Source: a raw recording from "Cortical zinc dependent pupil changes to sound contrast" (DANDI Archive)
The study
The authors played awake head-fixed mice background sounds of equal mean level but low or high contrast (narrow or wide spread of sound levels), while imaging auditory cortex and filming the pupil. They tested the role of synaptic zinc with the extracellular chelator ZX1, ACSF vehicle, and mice lacking the zinc transporter ZnT3.

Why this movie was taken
It is one trial of many, not chosen for its content. ZnT3 wild-type female AA0337, 48 days old, after cortical ZX1 infusion. Two-photon imaging of right auditory cortex, 5 frames/s; viral GCaMP6f (CaMKII promoter, mainly excitatory neurons) brightens as calcium rises. Left: fluorescence, over a narrow range (38.75-60.75 raw units). Right: dF/F against each pixel's 25th percentile, -3.6% (black) to +8.2% (white), so small fluctuations and noise look large. No sound 0-4 s; random chords (5-52 kHz) at low contrast 4-14 s, high contrast 14-24 s; no sound from 24 s to the end at 33.8 s. Three-frame smoothing; no motion or bleaching correction; depth shifts can cause field-wide mottling. No scale; orientation uncertain; the eye is not shown.

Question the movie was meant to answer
Does cortical fluorescence change with sound or its contrast after zinc chelation, and alongside pupil size?

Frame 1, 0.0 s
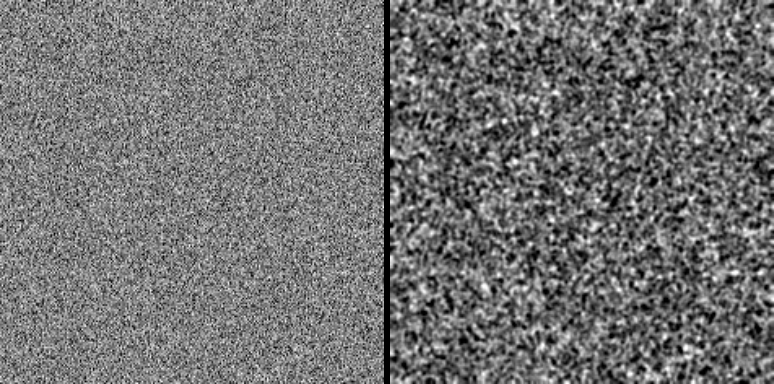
Excitatory neurons in this awake mouse's auditory cortex are in the silent period before the sound, but the frame shows neither the cells nor any coordinated activity among them. These cells receive tone-driven input through the thalamus and from one another, and local inhibitory neurons restrain them. When they spike, calcium enters through voltage-gated channels and GCaMP6f brightens within a fraction of a second, then dims over several hundred milliseconds.

In other work, auditory cortical neurons lower their gain when sound levels vary widely, and arousal, which pupil size tracks, also shifts their responsiveness. Many cortical glutamatergic terminals use ZnT3 to load zinc into vesicles. Released zinc restrains NMDA receptors, yet its net effect depends on the circuit: in awake mice, ZX1 lowered the responses of CaMKII-labelled excitatory neurons to sounds of 60-80 dB, at least partly because parvalbumin interneurons became more responsive (PMC5876454). With ZX1 here capturing zinc outside the cells, a weaker excitatory response is therefore at least as likely as a stronger one.

For now, the dF/F shows only fine grain, with no soma-shaped transient. The fluorescence is also grain alone, whereas GCaMP6f in other animals of this study outlines somata, vessels and unevenly bright neuropil in single frames. Almost no light from labelled tissue is recognisable here, so a quiet picture does not mean quiet neurons.

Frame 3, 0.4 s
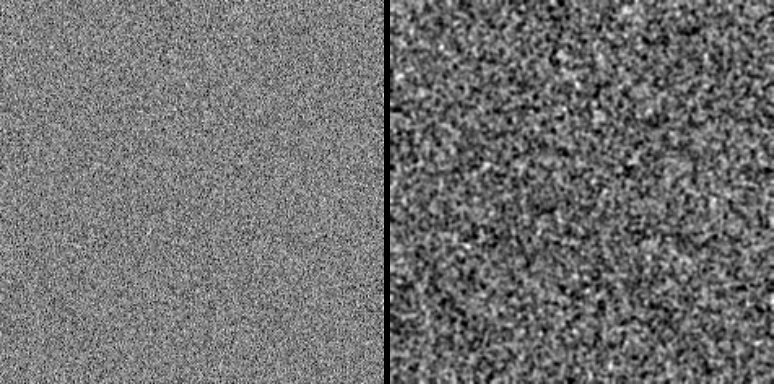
The excitatory neurons still show no detectable population response, as expected with no sound playing and tone-driven thalamic input therefore low. The dF/F grain becomes finer in contrast everywhere at once, with bright and dark extremes both shrinking. A shared calcium rise or fall would instead shift the whole field one way, so this is probably the smoothing having fewer frames to average at the very start, not a change in firing.

No soma-sized patch brightens and then fades over successive frames, as GCaMP6f would after a burst of spikes. The faint streak noted at the start cannot be followed convincingly, which makes noise the likelier explanation. Ongoing sparse spiking is still probable in an awake cortex, but it is below what this recording can resolve, and this pre-sound interval says nothing yet about how chelating zinc affects the circuit.

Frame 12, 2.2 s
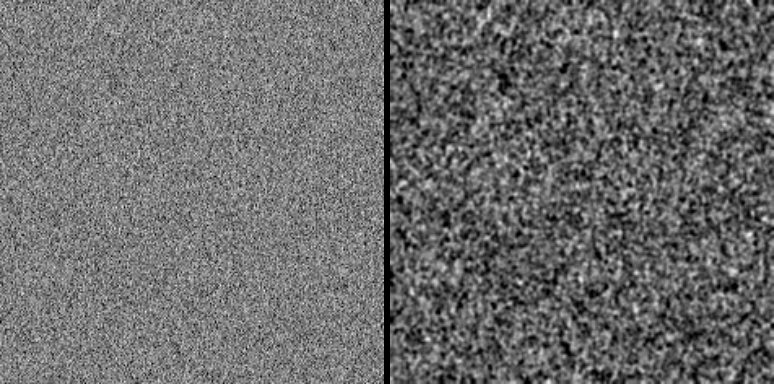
The excitatory neurons give no response that can be assigned to a cell through another 1.8 s of silence. No soma-sized patch brightens and fades the way GCaMP6f would after a burst. Bright specks change place from frame to frame instead of persisting at one site, so they look like noise rather than calcium in particular cells.

The whole field does dim gently, by about 0.3% between 1.2 and 2.2 s. This is a steady slide rather than frame-to-frame flicker, which is only about 0.05%. If GCaMP6f is the source, so diffuse a change would fit a small drop in neuropil calcium, perhaps as spontaneous activity or arousal ebbs. A drift in stray light or in the detector could do the same, and no structure in the field favours the tissue.

Awake cortex usually drifts in activity without sound, so this stretch mainly shows how much baseline wander a sound response must exceed. ZX1 should already be capturing synaptically released zinc, but its effect on resting activity cannot be read without visible cells.

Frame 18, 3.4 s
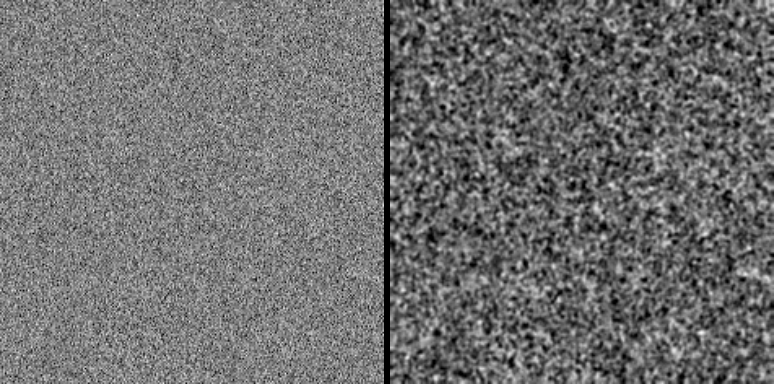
The excitatory neurons stay in the silence before the sound, with no transient that can be assigned to a cell. Specks that carry over from one frame to the next, such as a small bright patch near one edge of the field at 3.2 and 3.4 s, are no evidence of lasting calcium, because three-frame smoothing makes neighbouring frames share data.

The field as a whole brightens by about 0.3% between 2.8 and 3.4 s, so the earlier dimming did not develop into a sustained decline. Weak shared neuropil activity could do this, but so could changing stray light or detector drift. The trial's pupil record stays at its pre-sound size in this part of the silence, giving no sign of a rise in arousal, although its 2 s averages would blur a brief one. The chords start at 4 s, so this cannot be a sound response. A similar faint brightening after onset would therefore be weak evidence that sound drove the circuit.

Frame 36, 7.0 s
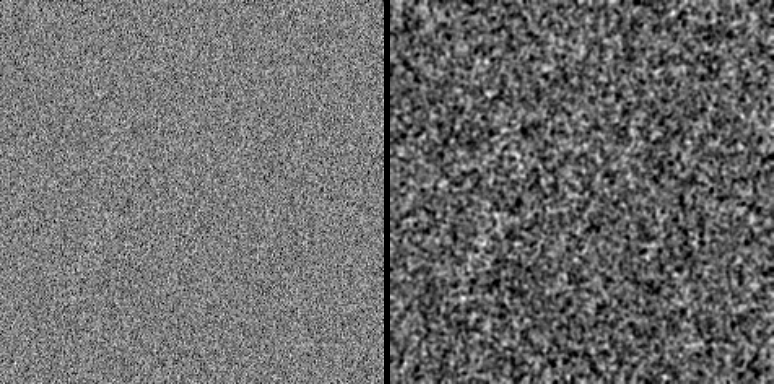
The chords have now played for 3 s at low contrast, and the excitatory neurons give no population response that can be detected. In other work, sound onset drives a brief thalamocortical volley, which fast inhibition and synaptic depression soon curtail. A strong shared volley should lift dF/F across the field just after 4 s. Instead, the signal is already falling from a small peak at 3.8 s and sits at its pre-sound mean at 4.6 and 5.2 s. It rises by only 0.1% near 5.6 s and is 0.2% below that mean by 7.0 s, all within the range seen in silence.

No soma-sized patch brightens and fades, though the chords may well be driving scattered, frequency-tuned cells too weakly to show here. Narrowly spread sound levels also give the circuit few large level changes to follow. Zinc chelation need not exaggerate the response: in awake mice, ZX1 lowered sound responses of these excitatory cells to louder sounds (PMC5876454). A flat trace would fit a damped response, but it fits failure to record the cells equally well.

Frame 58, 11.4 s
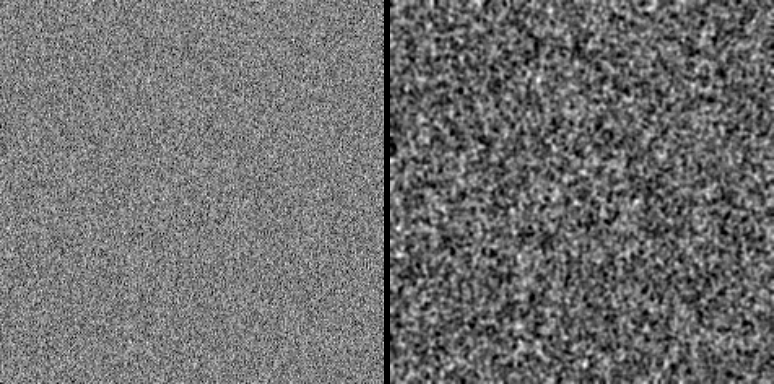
More than seven seconds into the low-contrast chords, the excitatory neurons still show no response that can be tied to the sound. The whole field dims to about 0.4% below its pre-sound mean near 7.6 s, slightly lower than at any moment of silence, recovers partly by 8.8 s, sags again at 10.0 s and climbs back to the mean by 11.4 s. A drop in shared neuropil calcium could do this, but no cell or neuropil pattern appears in it, so stray light or detector drift could too. Small soft patches at 7.8 and 9.2 s lie at different sites and do not persist, so neither can be assigned to a cell.

In other work, cortical gain settles within seconds or less of a change in contrast, and is higher when sound levels vary little. These neurons have therefore probably already adapted, with scattered tuned cells responding unseen. The pupil record is only a few percent below its pre-sound size, so no large arousal shift accompanies the dip. The slow wander means this stretch is a poor flat reference for high contrast at 14 s.

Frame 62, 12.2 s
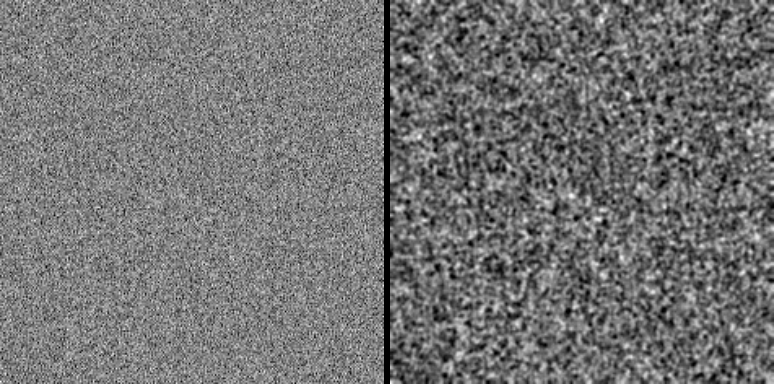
The excitatory neurons are in the same low-contrast sound, yet the field-wide signal climbs by about 0.35% in 0.8 s, passing above any level seen before the sound. The chord statistics do not change here, so no stimulus event explains it. A rise shared by the whole field could be diffuse neuropil calcium, but no cell, process or neuropil texture brightens with it, and stray light or detector drift would look the same. The pupil record is near or below its pre-sound size around this time, so the rise does not accompany a visible gain in arousal.

These views are consecutive, so a strong GCaMP6f transient in one cell, lasting several hundred milliseconds, should rise and fade at one site across them, and none does. A speck in the central field recurs at 11.8 and 12.0 s but is gone by 12.2 s, and a patch at the field edge spans only 11.6 and 11.8 s, both explained by smoothed noise. Each chord probably still recruits a few tuned neurons, with feedforward inhibition and depressed thalamocortical synapses keeping their responses small and scattered.

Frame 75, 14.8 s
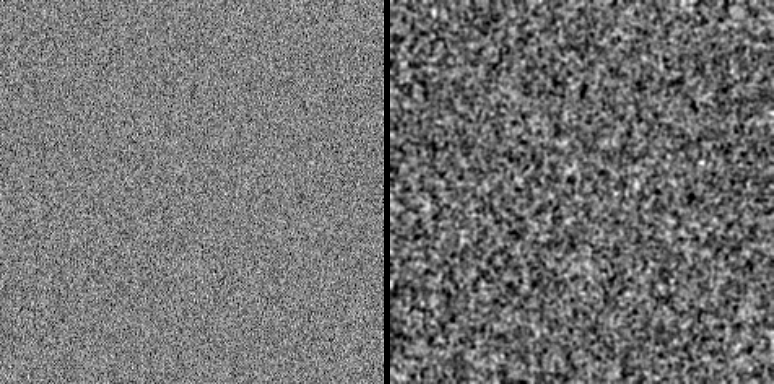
The chords switch to high contrast at 14 s, and the excitatory neurons give no detectable population response in the first 0.8 s. The mean level is unchanged, so any response must come from the wider spread of levels. In other work, gain set by low contrast is still high at the switch, so the loudest chords can drive a brief excess of firing before gain falls, with a median time constant of about 175 ms in anesthetized mouse auditory cortex (PMC6965083). A large shared excess should lift dF/F across the field by 14.4 s. Instead, the field-wide signal, which continued its rise to a crest 0.5% above the pre-sound mean at 13.2 s, was already falling before the switch. It holds near 0.4% until 14.4 s and drops to 0.24% by 14.8 s. Because the fall began under low contrast, it cannot be read as suppression by the new sound.

A compact speck at 14.0 s is gone by 14.4 s, and a faint streak at 14.4 s is lost by 14.8 s, so neither is convincing as a cell or neurite. Tuned neurons are probably adjusting their gain unseen, so whether ZX1 alters that adjustment remains open.

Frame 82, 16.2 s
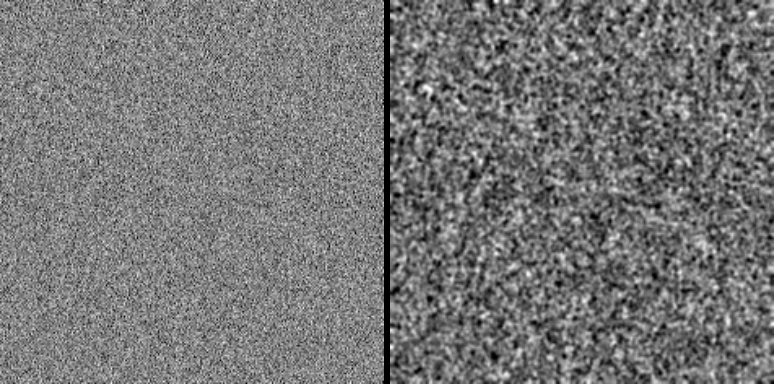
The excitatory neurons pass through the first 2.2 s of high contrast without a response that can be located in any cell, but the field-wide signal rises slowly, from about 0.25% above its pre-sound mean at 15.0 s to 0.6% at 16.2 s. A delayed, shared calcium rise under high contrast would look like this. It is weak evidence for one, because a rise of the same size occurred under unchanged low contrast, and it carries no cell or neuropil pattern. In other work, cortical gain has largely fallen by this point, so each loud chord evokes a smaller response than just after the switch. The pupil record is about its pre-sound size or slightly larger, so arousal offers no clear explanation; stray light or detector drift remains possible.

Two compact specks, one at 14.8 and 15.0 s, the other at 15.6 and 15.8 s, each vanish by the next view. GCaMP6f in a strongly firing cell should fade more gradually, so smoothed noise is likelier. ZX1 could lower or raise the loud-chord responses depending on how it affects inhibitory cells; neither can be judged here.

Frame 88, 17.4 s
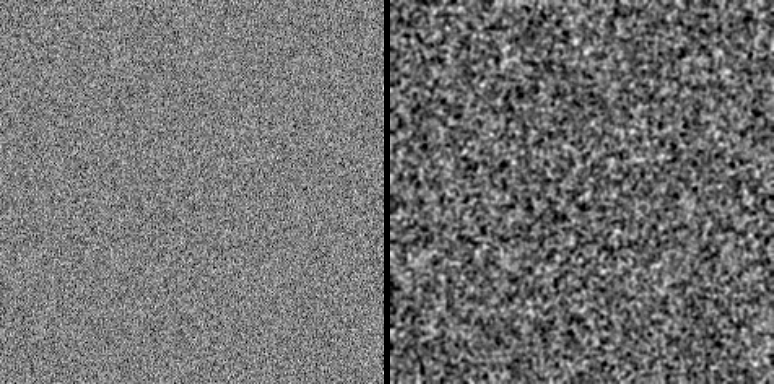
The excitatory neurons are now more than three seconds into high contrast, and the field-wide rise that peaked at 16.2 s reverses: the signal falls by about 0.4% to 0.15% above the pre-sound mean at 17.4 s, back inside the range seen in silence. GCaMP6f dims slowly enough to sum calcium across successive chords, so sustained, widely shared firing should hold a raised plateau while the sound continues. None holds. The fall is as large as the whole wander before the sound, but without a matching change in the chords or any local pattern it cannot be called suppression.

A compact speck in the central field at 17.0 s is gone by 17.2 s, and a soft patch at the field edge at 17.0 and 17.2 s is not evident at 17.4 s, so neither is convincing as a firing cell. Because the chords are random, they probably recruit different tuned neurons from moment to moment, whose calcium would not add up at one site. Such sparse firing, and any effect of ZX1 on it, would be missed here.

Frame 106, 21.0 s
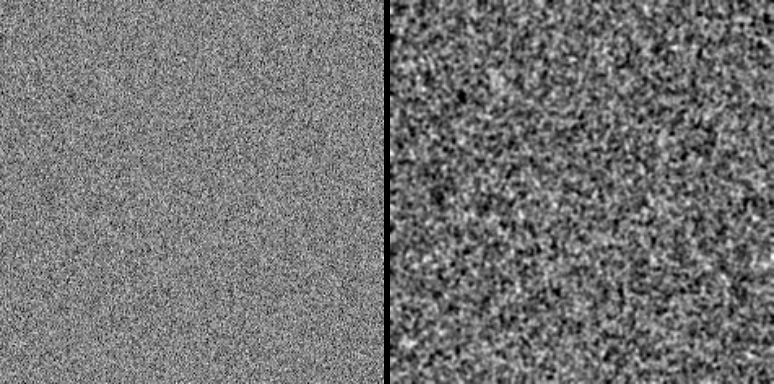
The excitatory neurons are seven seconds into high contrast as the mouse's arousal probably rises: the pupil record averages 131% of its pre-sound radius at 18-20 s, then 116% at 20-22 s. The field-wide signal does not rise with it. It stays 0.3-0.4% above the pre-sound mean from 18.0 to 19.2 s, sinks to 0.1% at 20.2 s and recovers to 0.4% by 21.0 s. In other work, arousal first depolarizes and then hyperpolarizes mouse auditory cortex and reduces responses to sound trains (PMC5883328). The late dip could fit that, but its size is no larger than the wander in silence and no neuron or neuropil pattern marks it as cortical.

Soft patches appear near the field edge at 18.6 s and elsewhere at 19.8 and 21.0 s. These views are far enough apart that smoothing shares no data between them, and neither of the first two patches persists into the next view, so noise is the likely source.

Inhibition and synaptic depression probably keep firing sparse through the continuing chords, leaving ZX1's effect untested.

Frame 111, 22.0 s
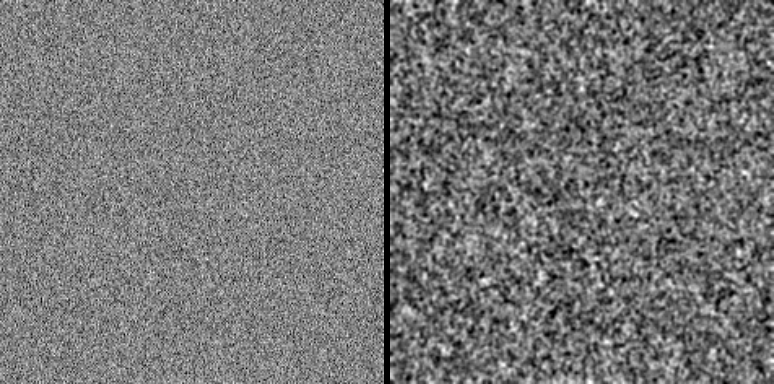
The excitatory neurons go through another second of high-contrast chords, the eighth, with no cell-sized transient. The field-wide signal steps up from 0.4% to 0.6% above its pre-sound mean by 21.2 s and stays at 0.5-0.6% through 22.0 s, so the partial recovery at 21.0 s did grow a little. A shared calcium rise is possible, yet nothing in the chord statistics changes here, no tissue pattern appears in the brightening, and the pupil is shrinking back from its dilation. Stray light or detector drift would look the same.

The soft patch at 21.0 s is still there at 21.2 s but not evident at 21.4 s. A weak, brief burst in one cell could look like this, yet smoothing shares data between neighbouring frames, and a strong GCaMP6f transient should outlast two views. A smaller bright spot at 21.6 and 21.8 s is likewise lost by 22.0 s, so neither can be assigned to a neuron.

The circuit has probably long since settled to its high-contrast gain, with random chords recruiting few cells at a time. Any ZX1 effect on those sparse responses cannot be seen here.

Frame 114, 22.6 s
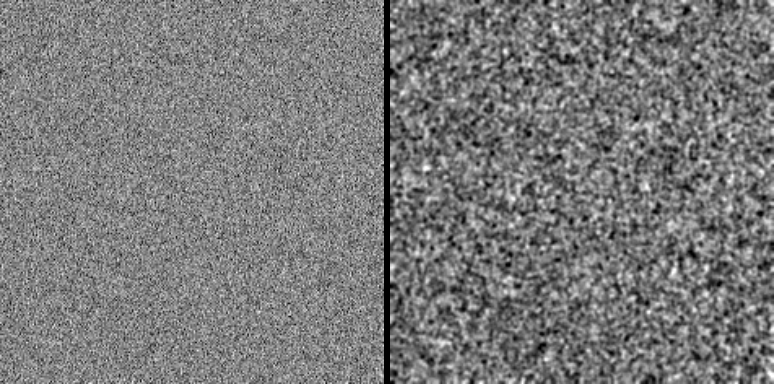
The excitatory neurons continue through the ninth second of high contrast, and the field-wide signal climbs from 0.6% above its pre-sound mean at 22.0 s to 0.9% at 22.4 s, easing slightly by 22.6 s. This completes a rise of about 0.85% since 20.2 s, nearly twice the full range seen in silence. Shared neuropil calcium building late in the high-contrast sound is one reading. Against a specific response, the rise began six seconds after the switch, it brightens the field without outlining any cell or neuropil, and the pupil is contracting. Stray light or detector drift is at least as good an explanation.

Two small bright spots in the central field at 22.0 and 22.2 s are lost by 22.4 s. A thin streak at 22.2 s might suggest an active dendrite, but it is not clear at 22.0 s and cannot be followed to 22.6 s, so chance alignment of noise is likelier.

The sound's end at 24 s is the next test. In other work, offset firing is weaker in primary auditory cortex than in the neighbouring anterior auditory field (PMC6610078), so a shared offset rise is possible but not assured.

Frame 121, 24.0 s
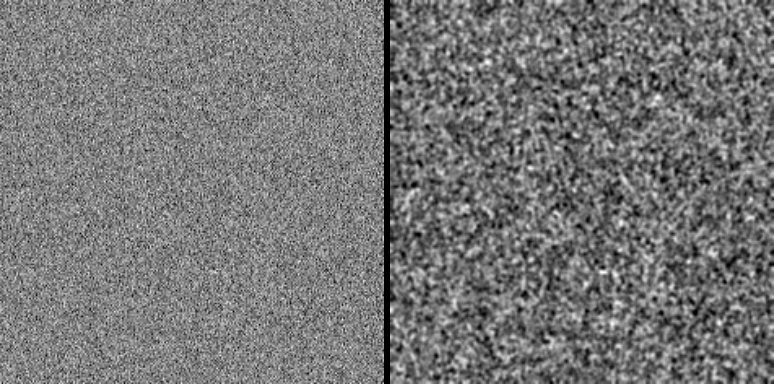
The excitatory neurons reach the end of the high-contrast chords with no cell-sized transient, but the field-wide signal finishes the sound raised. It dips from its 22.4 s crest to 0.6% above the pre-sound mean at 23.0 s, partly recovers to 0.7% at 23.4 s and is again 0.6% at 24.0 s. Over the ten seconds of high contrast it has averaged about 0.4% above its mean in silence. A small shared calcium build-up could do this; so could a baseline drift that began during low contrast, which is the simpler reading since no cells or neuropil are visible.

A compact spot at 23.6 s is gone by 23.8 s, faster than GCaMP6f should fade after strong firing. Thin streaks at 24.0 s are not clear at 23.8 s, so they cannot be assigned to active neurites.

The sound stops at this moment, too early to judge an offset response. In other work, such responses come partly from separate inputs and partly from rebound after inhibition, and here they would need a few more frames to show. If thalamic drive simply falls away, sparse tuned firing probably declines unseen.

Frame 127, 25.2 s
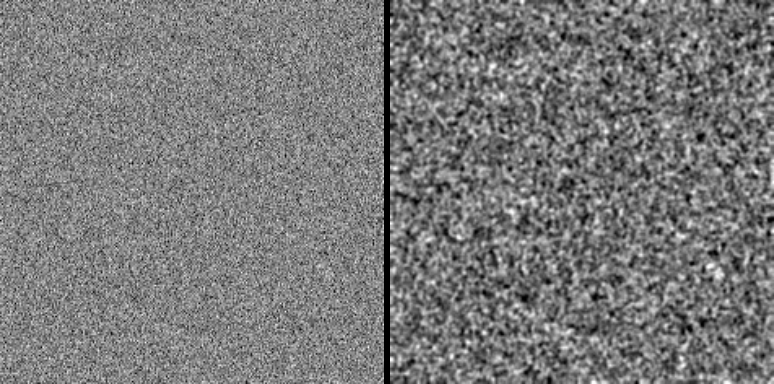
The excitatory neurons are back in silence and show no prompt offset response. A widely shared burst, whether from separate offset inputs or rebound after inhibition, should lift dF/F within a few frames. The field-wide signal instead stays flat, 0.6% above its pre-sound mean, from 24.0 to 24.6 s, and only then drifts up to 0.85% by 25.2 s. So slow and late a rise resembles the drift already under way during the sound more than an offset burst.

There is no step down either. If the chords had held up the raised signal through shared calcium, GCaMP6f should have dimmed as thalamic drive fell. That the signal stays up and then rises after the sound argues that the chords were not what was holding it up.

A thin streak at 24.8 and 25.0 s is not clear at 25.2 s, and another appears only at 25.0 and 25.2 s. Smoothing links those neighbouring views, so neither is a convincing active neurite. Any offset firing under ZX1 was too weak, too sparse or too poorly recorded to see.

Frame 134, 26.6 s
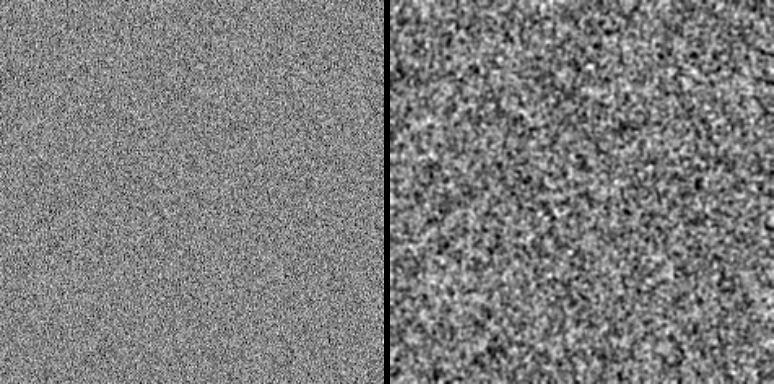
The excitatory neurons show no cell-sized transient through 2.6 s after the chords end, while the field-wide signal keeps creeping up, from 0.9% above its pre-sound mean at 25.4 s to 1.1% at 26.6 s. This is well above anything recorded before the sound. Renewed spontaneous activity shared through the neuropil could raise it, but the brightening outlines no somata, processes or neuropil. The pupil record is steady at 109-112% of its pre-sound size, so arousal is not climbing with it. Stray light or detector drift remains at least as likely.

A compact patch at 25.2 s weakens by 25.4 s and is not evident at 25.6 s. One cell's fading transient could look like this, but so could noise carried over by smoothing. Two smaller spots, at 25.4 and 25.6 s and at 26.2 and 26.4 s, are each lost by the next view.

In other work, depressed synapses recover and gain resets over hundreds of milliseconds to seconds of silence. The circuit is probably regaining responsiveness this way, but without a test sound that recovery, and any ZX1 effect on it, cannot show.

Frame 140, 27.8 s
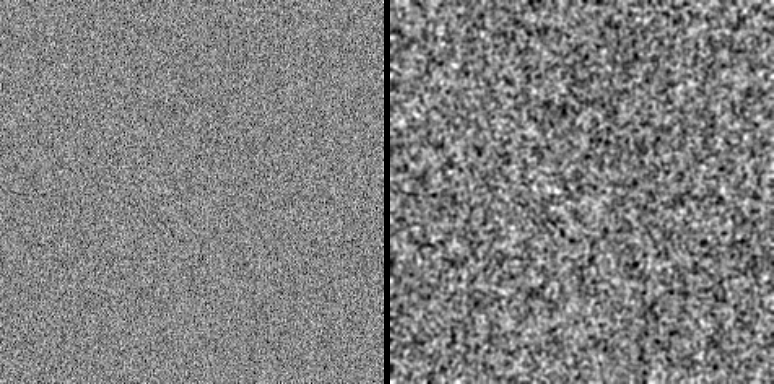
The excitatory neurons are nearly 4 s into silence when the field-wide signal reaches its highest point so far, 1.3% above its pre-sound mean at 27.0 s, then dips to 1.1% at 27.4 s and returns to almost 1.3% at 27.8 s. A crest in silence, higher than anything during either contrast, cannot be a direct response to the chords. Spontaneous activity shared across the neuropil is possible, but the pupil record shows no dilation now and no cell or neuropil pattern appears, so slow stray light or detector drift is at least as likely.

A faint, soft patch at 27.2 and 27.4 s is not clear by 27.6 s. A weak burst in one cell is possible, but smoothed noise explains it equally well. A short dark streak at 27.4 and 27.6 s is lost by 27.8 s, when a thin dark curve appears near the field edge. GCaMP6f firing would brighten a neurite, so neither marks a spiking process; noise is likelier.

The rise is no evidence that ZX1 released a synchronous burst: it took several seconds to build, far slower than a population discharge, and sparse spiking would be missed.

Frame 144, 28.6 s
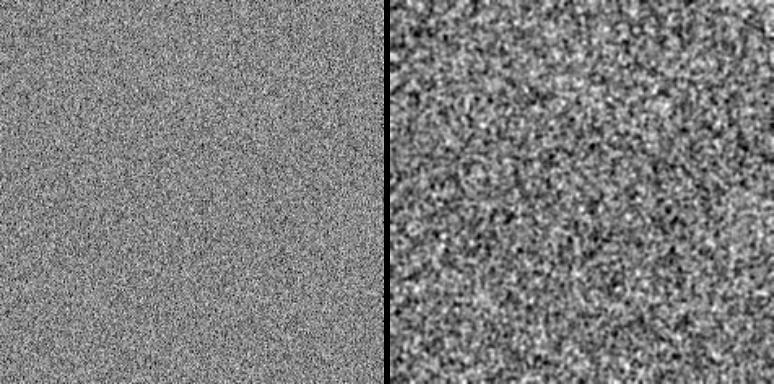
The excitatory neurons remain in post-sound silence, 4.6 s after the chords ended, with no cell-sized transient that stands out. The field-wide signal holds near 1.25% above its pre-sound mean until 28.4 s and then begins to fall, reaching 1.1% at 28.6 s. A level held for several seconds without sound fits slow baseline drift better than a synchronous burst, which GCaMP6f would show as a faster rise and decay.

A soft patch in the central field is clearest at 28.0 s, still present at 28.2 s and fading by 28.4 s. It is the kind of signal a small spontaneous burst in one cell or a bit of neuropil could give. However, it rises about four noise units above background, and patches as strong turn up somewhere in about one frame in nine. Three-frame smoothing also spreads a single noisy frame over three views, so chance explains it and it cannot be assigned to a neuron.

The dark curve at 27.8 s is gone by 28.0 s, and a short dark streak at 28.2 and 28.4 s is lost by 28.6 s, so neither marks a stable process. Sparse spiking would go unseen.

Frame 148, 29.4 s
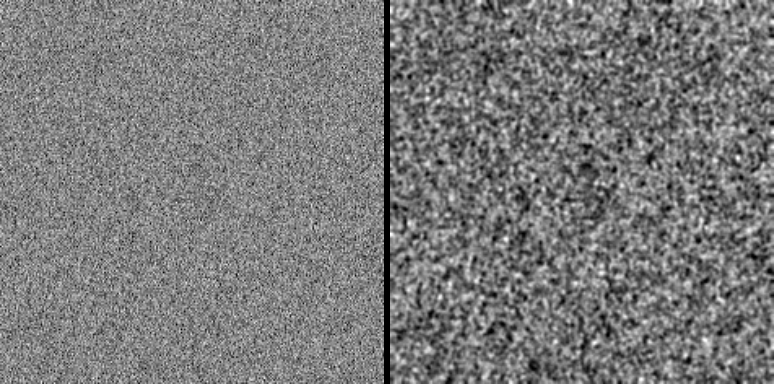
The excitatory neurons stay in post-sound silence, now 5.4 s after the chords, with no soma-sized patch that rises and fades as a GCaMP6f transient should. The field-wide signal continues its descent, from 1.0% above the pre-sound mean at 28.8 s to 0.9% at 29.4 s. A slow fall in shared neuropil calcium could do this, but the dimming follows no tissue structure, so a relaxing light or detector baseline is equally possible. The pupil record averages 115% at 28-30 s, slightly larger than before, so arousal is if anything rising as the signal falls.

A loosely darker area in the central field can be made out from 29.0 to 29.4 s. Less spontaneous firing could lower calcium locally, but dark patches as deep appear somewhere in a large share of the trial's frames and smoothing links these views, so it is not evidence of inhibition. Spontaneous spiking probably continues sparsely and unseen, whatever ZX1 is doing to it.

